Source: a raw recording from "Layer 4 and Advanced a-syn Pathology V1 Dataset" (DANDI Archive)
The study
Alpha-synuclein preformed fibrils, which seed Lewy-like aggregates, were injected into mouse primary visual cortex (V1). Neuronal calcium was imaged in vivo to follow layer 4 activity 3-6 months after injection (Scnn1a-Cre:GCaMP8s mice) and activity at an advanced stage (Thy1-jRGECO1a mice).

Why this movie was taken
It is one of many runs, visual stimulation or spontaneous, collected across mice and ages; it was not chosen for what it shows. Live mouse 1845, V1, 3 months after injection; whether it received fibrils or was a control is not stated. The run is labelled DG, read as drifting gratings; stimulus times are not stored. Two-photon imaging of GCaMP8s, targeted mainly to layer 4 excitatory neurons: it brightens when they fire and does not label aggregates. Left: fluorescence, fixed contrast. Right: same field, dF/F above each pixel's 30th percentile in this clip, black 0% to white +81%; fine speckle is noise and embossed edges are tissue motion. Raw rate 10 Hz, 4 frames averaged, so 0.4 s per movie frame; 150 frames, 0 to 59.6 s, from raw frames 145-744 of 1500. Frames rigidly aligned (largest shift 2 px) and smoothed; bleaching not corrected. Scale not recorded; the picture may be rotated or mirrored.

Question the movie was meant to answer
During a visual stimulation run, which cells in this field change in calcium signal, if any, when, how strongly, and how far together?

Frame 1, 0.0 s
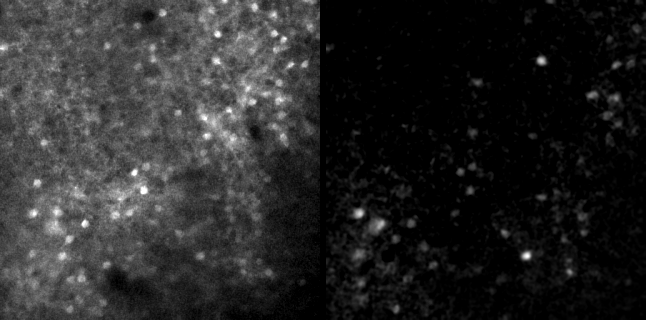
These are mainly layer 4 excitatory neurons in the visual cortex of a live mouse, the main cortical target of visual input from the thalamus. When thalamic and neighbouring cortical synapses drive such a cell to spike, calcium enters through voltage-gated channels and GCaMP8s brightens, rising quickly and fading as calcium is cleared. Small round cell bodies sit in a diffuse haze of labelled dendrites and axons; the dark gaps are probably blood vessels, and the dim corner may be vessel shadow or weaker expression.

Drifting gratings would normally recruit neurons tuned to particular orientations or directions, intermingled in mouse V1. The wider study asks whether seeded alpha-synuclein pathology alters this activity, but this animal's treatment is unknown and GCaMP cannot show aggregates.

The clip opens about 14.5 s into the run with a sparse subset already active. A few somata are strongly above their own baselines, several more are modestly raised, and one active patch includes surrounding neuropil; most of the field is near baseline. One strongly active cell is unremarkable in raw fluorescence, while the brightest resting-looking soma is only modestly raised, so raw brightness partly reflects indicator level or resting calcium. Whether a grating is on is unknown.

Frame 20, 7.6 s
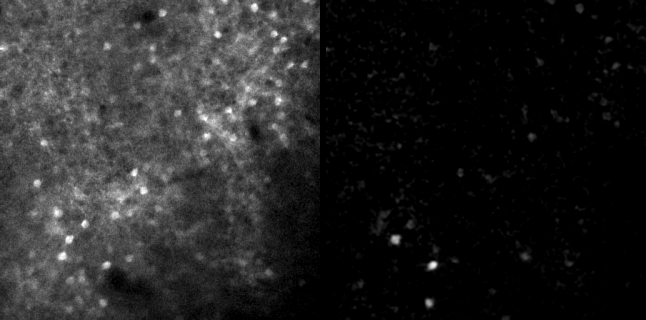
Activity passes from the opening group to a different small set of neurons, with one short response between them. A soma near the dark, probably vascular, gap flares at 0.4 s, peaks near 1.2 s and fades by 2.8 s, which fits a brief burst. By then the cells that were strong at 0 s are at or near their baselines, as expected when firing slows and calcium is cleared, although the whole field is also dimmer by about a fifth, so part of the fall is shared.

Three somata near the same gap then respond in sequence: one is strongly raised by 5.2 s, a second climbs from 6.0 s and is strong by 6.4 s, and the third is strong only at 6.8 s. All three have partly faded at 7.6 s, so they overlap without sharing an onset. Different tuning or different synaptic drive could explain this.

The neuropil rises over 0.4-1.2 s, most in the half of the field containing these cells, is gone by 1.6 s, and returns more weakly at 5.2 s. This could be shared input to dendrites and axons, but two rises cannot establish stimulus locking. One soma in the active cluster is bright in raw fluorescence yet dark in dF/F: it follows its surroundings here and gives no sign of a response of its own, so its brightness probably reflects indicator level or resting calcium.

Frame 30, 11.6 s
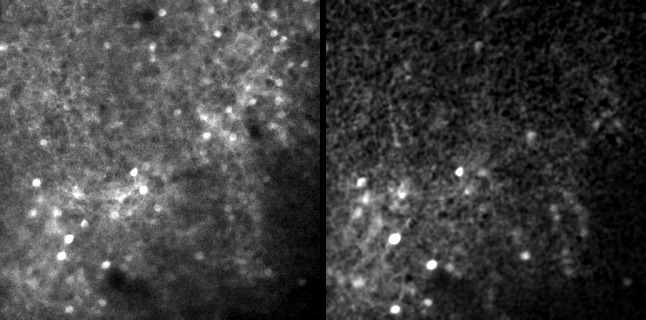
The local population shifts from a few firing cells to broader recruitment. All three neurons near the probable vessel brighten together at 8.4 s and then decline, one nearly to baseline and the other two only partly. At 10.4 s the two lasting cells jump back to strong within one frame, from lows at about 10.0 s, so they share this onset; the jump is more consistent with renewed spiking than with slow calcium clearance from a single burst. Both then sit at the display ceiling, so their true peaks cannot be compared. The third neuron is weak until it strengthens again at 11.2 s.

Between 10.8 and 11.6 s, roughly eight more somata join them and the surrounding neuropil rises, by about 25% on this side of the field against 5% or less in the far corners. A weaker neuropil rise confined to this side at 10.4 s precedes it, suggesting growing shared input, whether visual, recurrent or linked to arousal. Several of these somata also brighten in raw fluorescence, supporting real activity, although tissue movement at 11.6 s could contribute. Grating timing remains unknown.

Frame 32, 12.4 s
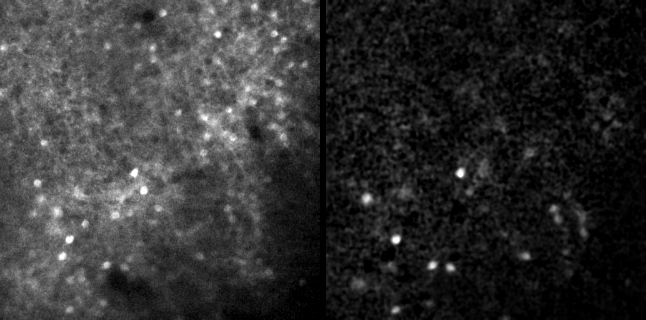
The broad recruitment proves brief, and activity contracts back toward a few strongly raised neurons. The neuropil rise has lost about a quarter of its mean strength by 12.0 s and more than half by 12.4 s, by when it lingers only faintly across much of the field. Many of the modestly raised somata fade with it, so the strongest shared drive was probably a short pulse. Tissue motion may have exaggerated the 11.6 s peak.

The neurons do not switch off together. At the field's edge, one strongly raised soma drops sharply by 12.0 s and is near baseline at 12.4 s, while its close neighbour brightens and stays raised. Beside the probable vessel, another neuron climbs from modest to strong by 12.0 s and is still bright at 12.4 s, next to a lasting cell that is now declining. These responses outlast the local neuropil signal, which argues against simple neuropil contamination and fits cell-specific spiking or tuning. The other lasting cell also dims, probably as firing slows, and a more distant, weakly active group persists.

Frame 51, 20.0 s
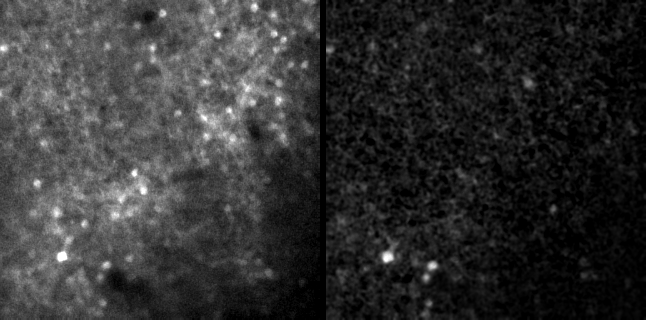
Activity turns over again: most of the neurons active at 12.4 s fall quiet and a different small group takes their place. The cell that had lit up at the field's edge dims by 14.8 s, as do one of the pair beside the probable vessel and several others, consistent with less spiking and calcium clearance. The pair's other member remains raised through 20.0 s apart from one shared dip, probably from repeated or sustained spiking.

At about 15.2 s neuropil rises by roughly 6-15% in the half of the field holding these cells while the other half stays at its usual level, so the shared input is regional. A close neighbour of one fading soma, bright in raw fluorescence at 12.4 s but not above its own baseline, climbs from 14.8 s, is strong by 16.4 s and is still strong at 20.0 s. Across the field another neuron becomes strong at 14.8 s, stays raised until 17.6 s and then declines, while one near the vessel is strong only from 15.2 to 16.4 s. These staggered onsets and unequal durations fit different tuning or synaptic drive.

Somata and background drop together at 18.0 s and stay low through 18.8 s, about 11% below the usual level, then recover by 19.2 s. The fine structure of the tissue stays well matched, so a large focus change is unlikely; a shared fall in activity is possible, but a change in light delivery or collection cannot be excluded.

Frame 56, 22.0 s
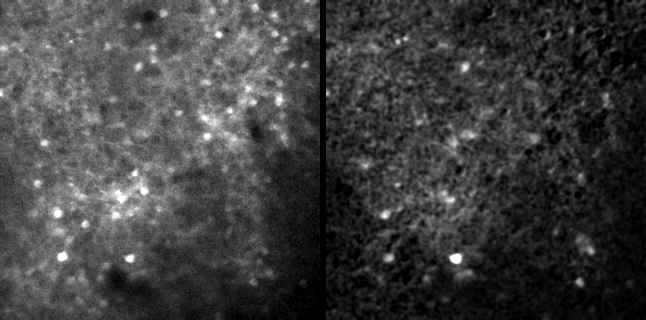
The network hands over to new cells and then is broadly recruited again. The neuron that was strongest at 20.0 s stays high through 21.6 s and dips only in the 22.0 s frame, when tissue moves, so the dip need not mean less spiking. The smaller responses beside the probable vessel fade between 20.8 and 21.6 s, consistent with slower firing. Across the vessel, another neuron rises clearly from 20.8 s and is at the display ceiling from 21.6 s. It brightens in raw fluorescence too, and its ramp suggests continued spiking. A distant soma starts at 21.2 s and also strengthens.

These two are early participants in the broader event. Neuropil strengthens from 21.2 s, already covering about 40% of the field, and then nearly doubles at 22.0 s, when many more somata rise together, probably through shared visual, recurrent or arousal-related input. Embossed texture shows that motion contributes to this last step, but several compact somata brighten in raw images.

The broad rises at 1.2, 11.6 and 22.0 s look evenly spaced, but weaker ones at 5.2, 8.8 and about 17 s fill the gaps, and the whole-field signal does not repeat at that interval, so no rhythm can be claimed.

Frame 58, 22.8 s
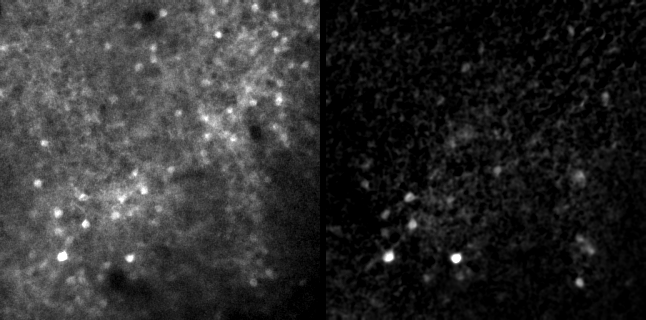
The broad recruitment collapses within 0.8 s, leaving a small group of strongly active neurons, much as after the 11.6 s event. The neuropil rise is much weaker by 22.4 s and largely gone at 22.8 s, and most of the modestly raised somata fade with it, so the shared drive was again probably brief.

The neuron that led the event stays strongly raised, which suggests continued spiking. The neuron that was strongest at 20.0 s is also back at full strength by 22.4 s after its single-frame dip, so it spans the whole event and was probably spiking throughout. Two of its neighbours then brighten at 22.8 s, as the population signal falls. Far from them, the soma that rose early, at 21.2 s, has faded to a weak signal, while another in the dim region that joined around 22.0 s persists. These unequal durations could reflect different tuning or recurrent excitation from recently active cells.

Some somata and background dim in raw fluorescence while others appear, so tissue movement or a small focus shift may exaggerate both the collapse and the newest responses.

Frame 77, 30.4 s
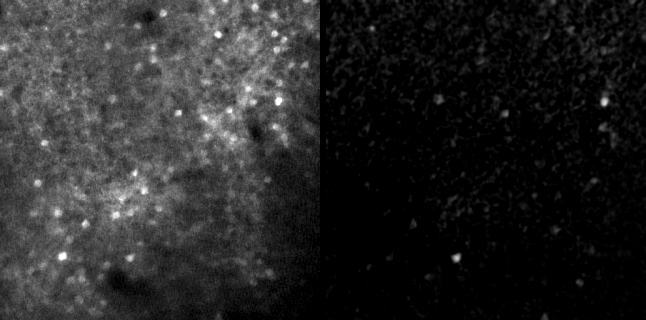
The population settles back to sparse firing, interrupted by one broad recruitment and then a rise that is almost all neuropil. The two neurons on either side of the probable vessel stay strongly raised from 22.8 to 26.8 s, far longer than GCaMP8s decay from one burst would explain, so they probably keep spiking. They then part: one, active since about 16 s, is weak by 28.0 s and near baseline by 29.2 s, while the event's leader stays raised, brightens again at 29.6 s and is still raised at 30.4 s. The late-joining neighbours fade by 25.2 s.

At 26.4-26.8 s neuropil and several scattered somata rise together, then collapse by 28.0 s. Strong embossing on one side shows tissue motion there, but compact somata elsewhere also brighten in raw fluorescence, supporting some real shared drive. At 28.8 s neuropil rises again, as widely as before and quite evenly, yet few somata join. This could be shared input to dendrites and axons that drives little local spiking.

A distant edge group is also active: one neuron is raised by 28.0 s, dips, and strengthens again at 30.0 s, suggesting renewed firing, while a nearby one fades.

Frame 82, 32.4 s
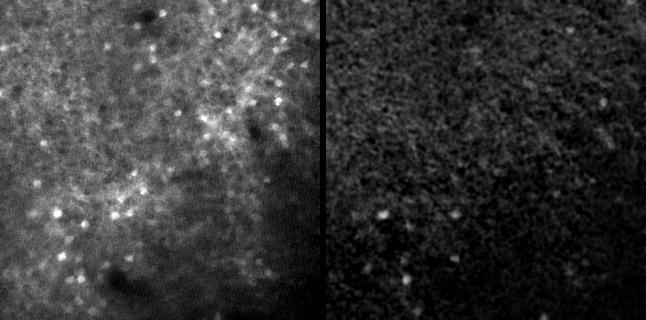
Activity is handed over again: older responders wind down while a new group beside the probable vessel takes over. The long-active neuron beside the vessel, still strong at 30.8 s, fades stepwise to a weak signal by 32.4 s. The raised edge neuron holds to about 31.6 s and then declines, both consistent with slower firing and calcium clearance. Meanwhile, one soma climbs from faint at 30.8 s to strong by 32.0 s and brightens in raw fluorescence too, so it is probably spiking repeatedly. A second follows from 31.2 s, and a third strengthens only at 32.4 s.

Neuropil begins rising at about 31.6 s, after the first two, and spreads broadly by 32.4 s, strongest in the half of the field away from these cells. Few somata there join in, unlike at 22.0 s, so this may be shared input to dendrites and axons with little local spiking. Streaky texture at 32.4 s shows that motion contributes, and a focus shift cannot be excluded.

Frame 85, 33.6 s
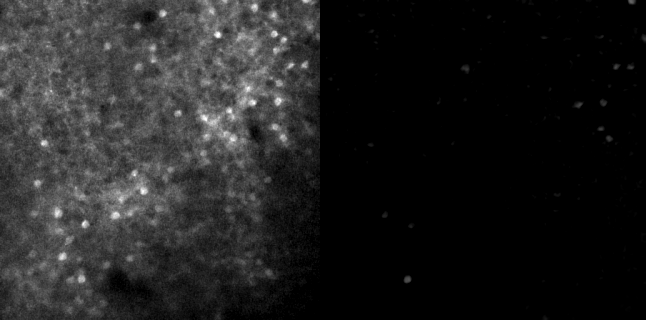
The shared drive subsides and the local network becomes unusually quiet. The broad neuropil signal persists at 32.8 s, thins by 33.2 s, lasting longest in the half of the field where it was strongest, and is gone by 33.6 s, consistent with less synaptic input and calcium clearance. Nearly the whole background then sits at or below its own baseline, and raw fluorescence dims too, so a focus shift may add to the final drop.

Beside the probable vessel, the two strongest neurons part: one fades to a faint signal by 33.6 s, while the other remains the strongest cell, though weaker. A nearby soma rises at 32.8 s, peaks at 33.2 s and is nearly quiet at 33.6 s, a short response that fits a brief burst. The newest responder at 32.4 s has already faded by 32.8 s.

Across the field, about six somata are weakly raised, some from 32.8 s, and outlast the neuropil. They probably reflect cell-specific firing, although changing focus could reveal some of them.

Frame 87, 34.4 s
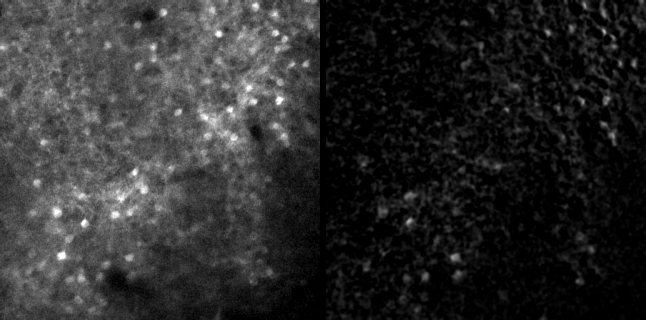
The quiet holds through 34.0 s, then gives way at 34.4 s to a weak, widespread rise that mixes probable activity with tissue movement. The cell by the probable vessel that was strongest at 33.6 s is faint by 34.0 s and has dimmed in raw fluorescence too, so its firing has probably slowed or stopped and calcium is being cleared.

At 34.4 s about six somata on that side of the field become modestly raised together. They are compact, and at least one beside the vessel brightens in raw fluorescence, which favours a shared synaptic drive, though a focus shift could contribute. The faint neuropil signal is less secure. On the far side, the weakly raised somata of 33.6 s mostly turn into crescents from 34.0 s, a sign of displacement, so only one, still compact and slightly stronger at 34.0 s, credibly stays active. The mouse may have moved; in other work movement and arousal raise V1 activity, but neither is measured here.

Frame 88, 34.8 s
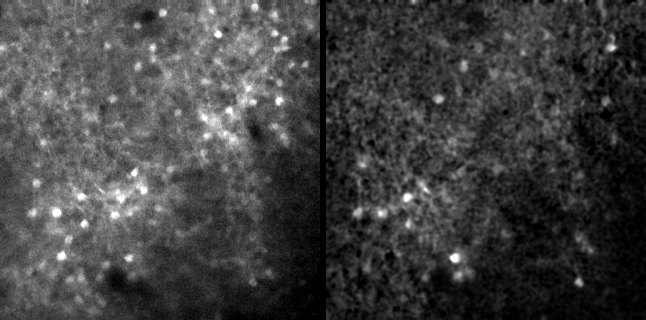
The weak rise at 34.4 s grows within 0.4 s into another broad recruitment. Diffuse neuropil brightens across most of the field, least in and around the dim corner, probably as dendrites and axons receive shared visual, recurrent or arousal-related input. Some of the somata modestly raised at 34.4 s lead the way: the neuron beside the probable vessel and one in the bright cluster become the strongest, and a neighbour in that cluster also climbs. They brighten in raw fluorescence too, and their earlier start favours real spiking. The vessel-side neuron is the same cell that led the 22.0 s event, so it has now been an early participant twice. Not all early cells follow, as one in the cluster does not strengthen.

Other somata, including isolated ones in quieter neuropil and one at the far edge, become raised only now. Some may be coming into focus: one such cell appears in raw fluorescence as another nearby dims to below its own baseline, and a thin process also emerges. The fine tissue structure is also less well matched than in most frames, so displacement or a focus shift probably exaggerates this event, which comes only 2.4 s after the last.

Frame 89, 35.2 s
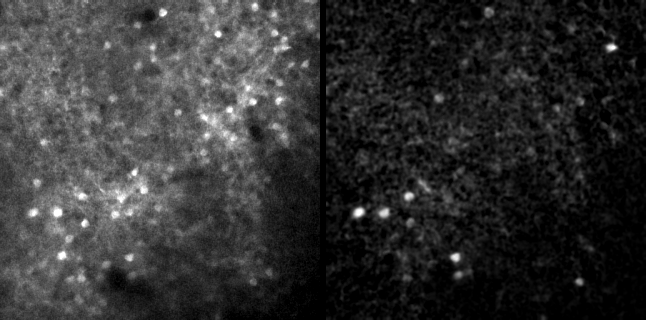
The shared drive ends almost as soon as it peaked, and activity narrows to a few neurons, as after the 11.6 and 22.0 s events. The neuropil signal collapses across the field within 0.4 s, probably as synaptic input to dendrites and axons falls, although a return of focus or position could sharpen the drop. The isolated somata in quieter neuropil weaken or nearly vanish with it.

Two early leaders, the neuron beside the probable vessel and one in the bright cluster, dim only partly, so calcium is probably clearing as they fire less. At the cluster's outer side, a neuron only modestly raised at 34.8 s becomes one of the strongest cells and brightens in raw fluorescence; its neighbour strengthens slightly. Their rise against falling neuropil argues for cell-specific spiking, perhaps from different tuning or recurrent input. A far-edge soma also strengthens, but its sideways stretching suggests motion contributes. The thin process stays faintly visible, so it may be a dendrite with lingering calcium or still partly in focus.

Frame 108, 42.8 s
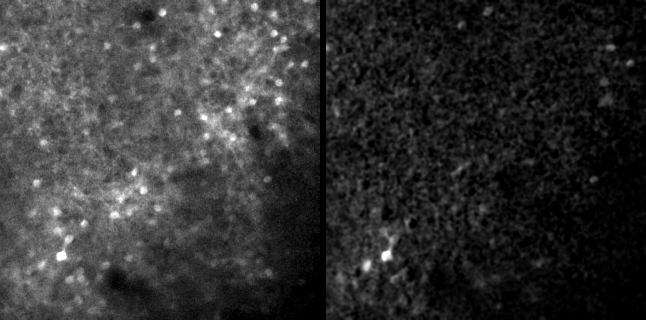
The network falls back to sparse firing, then a small local group takes over. The cluster neurons raised at 35.2 s fade by 37.6 s, while the cell near the probable vessel fades more slowly, as expected when spiking slows and calcium clears. The thin process instead brightens at 36.4 s, with a neuropil rise on its side of the field, and is nearly gone at 37.6 s, so lingering calcium, suggested earlier, fits poorly; a local dendritic calcium signal or a focus shift is likelier.

One soma beyond the cluster jumps from weak to strong between 37.6 and 38.0 s, stays high through a broad, nearly soma-free neuropil rise at 39.6-40.0 s, is weak at 41.6 s and is strong again at 42.8 s, probably from renewed spiking. Its neighbour is the neuron that was active from about 16 to 27 s. It is modest around 40-41 s, near baseline at 42.0-42.4 s, then very strong at 42.8 s, together with a forked process apparently joined to it. A thin process left this soma in the same direction at 16.8 and 23.6 s, favouring dendritic calcium entry with its spikes. Part of the fork may be another small soma on that path, which was already raised at 42.4 s, and motion or focus could have helped reveal it.

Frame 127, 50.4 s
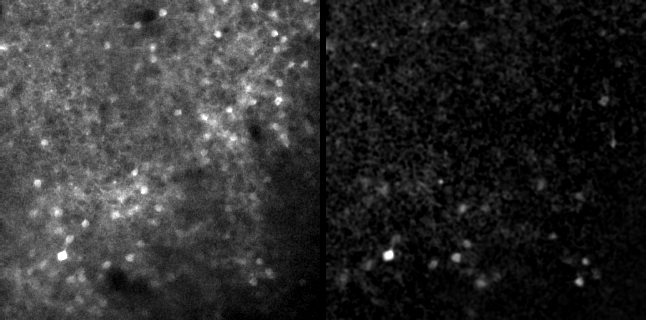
One neuron anchors local activity while its companions turn over, until the broadest neuropil rise so far crosses the field. The bright soma that surged at 42.8 s stays strong at 44.0 s, dips to a low at 45.6 s, is strong again from 46.4 s, weakens to another low at 49.6 s and is very strong at 50.4 s. These repeated rises suggest renewed spiking, not one slow calcium decay. Its neighbour fades by 45.2 s but rises again with it at 46.4-46.8 s, as local neuropil on that side also rises, so the pair shares some onsets but not durations. The fork is not seen again, yet a short process still leaves the soma at 46.8 s, so a dendrite remains plausible.

Another soma flares at 48.0-48.4 s and fades by 50.0 s, fitting a brief burst. At 48.8 s neuropil rises over more than four fifths of the field, and about 25 somata are at least modestly raised between 48.4 and 50.0 s, so this is a broad recruitment. It probably reflects shared visual, recurrent or arousal-related input; embossing and brightening even over probable vessels show that tissue motion or scattered light adds to it. The vessel-side neuron that led the 22.0 and 34.8 s events is strong only at 49.2 s, after the peak, so it is not always early. By 50.4 s the neuropil has fallen, but that cell and a small group in the dim region remain raised, which favours cell-specific firing.

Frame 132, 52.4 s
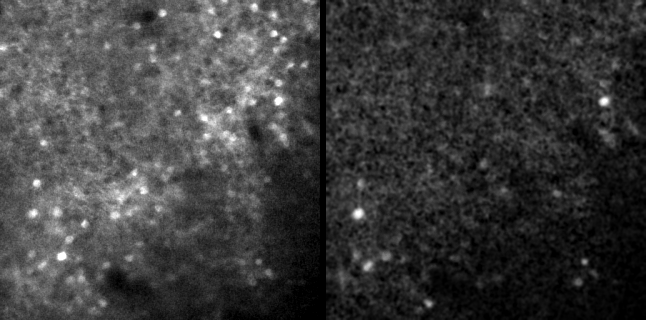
Activity hands over from the anchoring neuron to two widely separated cells with different onsets, while shared neuropil activity builds. The anchor dims from 50.8 s and is modest by 51.6 s, consistent with reduced firing and calcium clearance, although it remains bright in raw fluorescence. The responders near the lower probable vessel and in the dim region fade more gradually.

Across the field, beside the dim corner, the edge neuron that was active around 28-31 s is faint at 50.4 s, clearly raised by 50.8 s and stays at or near the display ceiling from 51.2 to 52.4 s, probably through continued spiking. Its close neighbour rises only modestly and soon weakens, so nearby cells again share timing only loosely. A second soma, in the anchor's part of the field, is modest at 52.0 s and strong at 52.4 s. Both main responders brighten in raw fluorescence, favouring real activity.

The neuropil rises from 50.8 s, first in the half of the field away from the anchor, and by 52.4 s covers about two thirds of the field, as widely as at 22.0 s, yet few somata join. Tissue structure stays well matched, so this is more likely shared input to dendrites and axons with little local spiking than a focus change.

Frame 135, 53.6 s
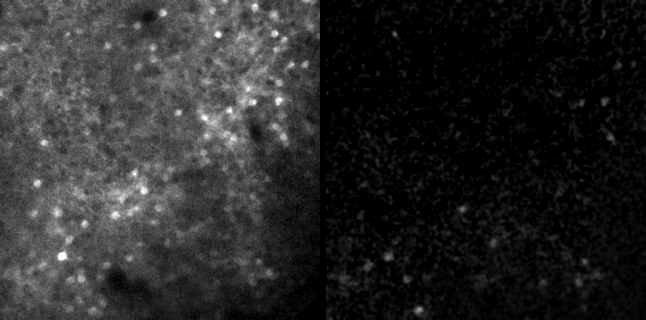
The network falls quiet again as both neurons that took over by 52.4 s stop responding. The soma in the anchor's part of the field is clearly weaker at 52.8 s, faint at 53.2 s and gone by 53.6 s. This short response fits a brief burst followed by calcium clearance. Across the field, the longer-active cell also drops, and only a faint signal remains at 53.6 s. Both dim in raw fluorescence, supporting a real fall in firing.

The neuropil thins at 53.2 s and sits mostly at or below baseline by 53.6 s, probably as shared input weakens, although the background also dims in raw fluorescence and a focus shift may add to it.

A few cells resist the decline. Near the lower probable vessel, one soma fades as its immediate neighbour becomes raised from 52.8 s and appears in raw fluorescence; separate firing or changing focus could explain this. A central soma rises from faint at 52.8 s to modest by 53.2 s and persists, which favours weak cell-specific spiking.

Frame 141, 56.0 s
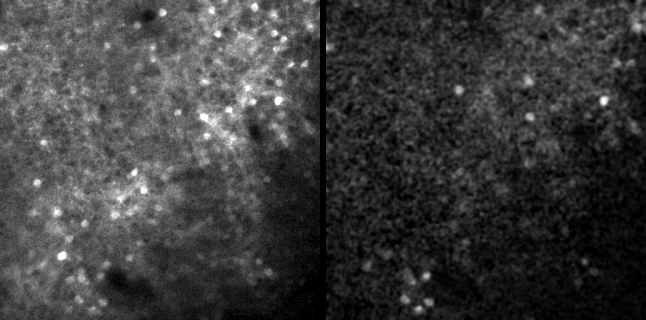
Shared drive returns after the quiet in two quick steps with a plateau between them. The neuropil is still low at 54.0 s, steps up within one frame at 54.4 s to cover about a quarter of the field, holds near that level to 55.6 s, and then nearly doubles at 56.0 s, strongest in the half of the field away from the lower probable vessel, probably as synaptic input to dendrites and axons grows.

Near that vessel, one small group replaces another. Two or three somata strengthen at 54.0-54.4 s and fade by 56.0 s, while neighbours closer to the vessel grow from a few faint cells at 54.4 s to about five at 56.0 s. They rise where the neuropil increase is smallest, favouring local, cell-specific spiking.

Across the field, the edge neuron that was strong at 52.4 s is raised again by 54.8 s and strengthens further at 56.0 s, probably through renewed spiking. At 56.0 s three others nearby brighten sharply together; two were only faintly and intermittently raised before, which fits shared input pushing them to spike. One newly appears in raw fluorescence as another soma dims, so a focus shift may exaggerate this last step.

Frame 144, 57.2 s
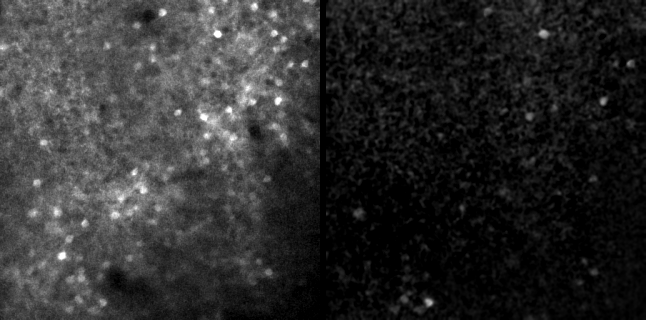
The shared drive drains away in under 1 s, leaving a few separately active neurons. Neuropil spreads slightly further at 56.4 s, so 56.0 s was not quite its peak; it then thins by 56.8 s and covers little of the field by 57.2 s, probably as synaptic input falls. Streaky texture at 56.4 s suggests some motion, and a focus shift could exaggerate the fall.

Of the three somata that brightened together, one is gone by 56.8 s, another is faint by 57.2 s and the third stays modest, so a common onset did not mean common duration. The long-active edge neuron also weakens, consistent with slower spiking. By the lower probable vessel, the group of about five holds through 56.4 s, then shrinks to one clearly raised cell.

A different neuron becomes strong only at 56.8 s and persists as neuropil falls. It brightens in raw fluorescence too, favouring cell-specific spiking. A distant soma near the opposite edge becomes modestly raised at 57.2 s.

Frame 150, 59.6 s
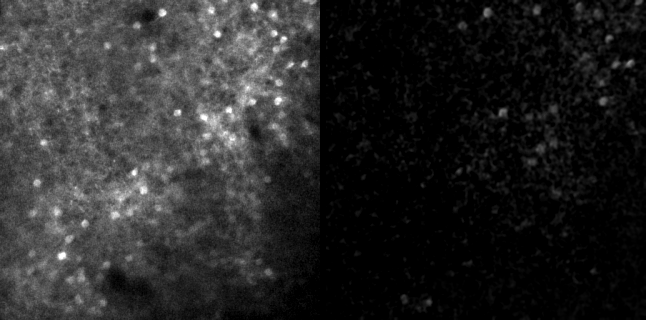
The network falls nearly silent, then recruits one side of the field as the clip ends. The neuron that became strong at 56.8 s weakens stepwise and is almost gone by 58.8 s, with matching dimming in raw fluorescence, as expected when firing slows and calcium clears. The cell by the lower probable vessel fades more gradually. Faint neuropil patches at 58.0-58.4 s bring little somatic response and coincide with motion texture. By 59.2 s almost the whole background is at or below baseline.

Out of this quiet, a few somata in the bright-cluster side are weakly raised from 58.8-59.2 s, including a close pair at the edge. At 59.6 s they are joined by roughly eight others and local neuropil, while the opposite half stays quiet. This again looks like a few leaders followed by shared input, here regionally confined, although a tilt or focus shift could contribute. The clip ends before its duration, or any link to gratings, can be judged.

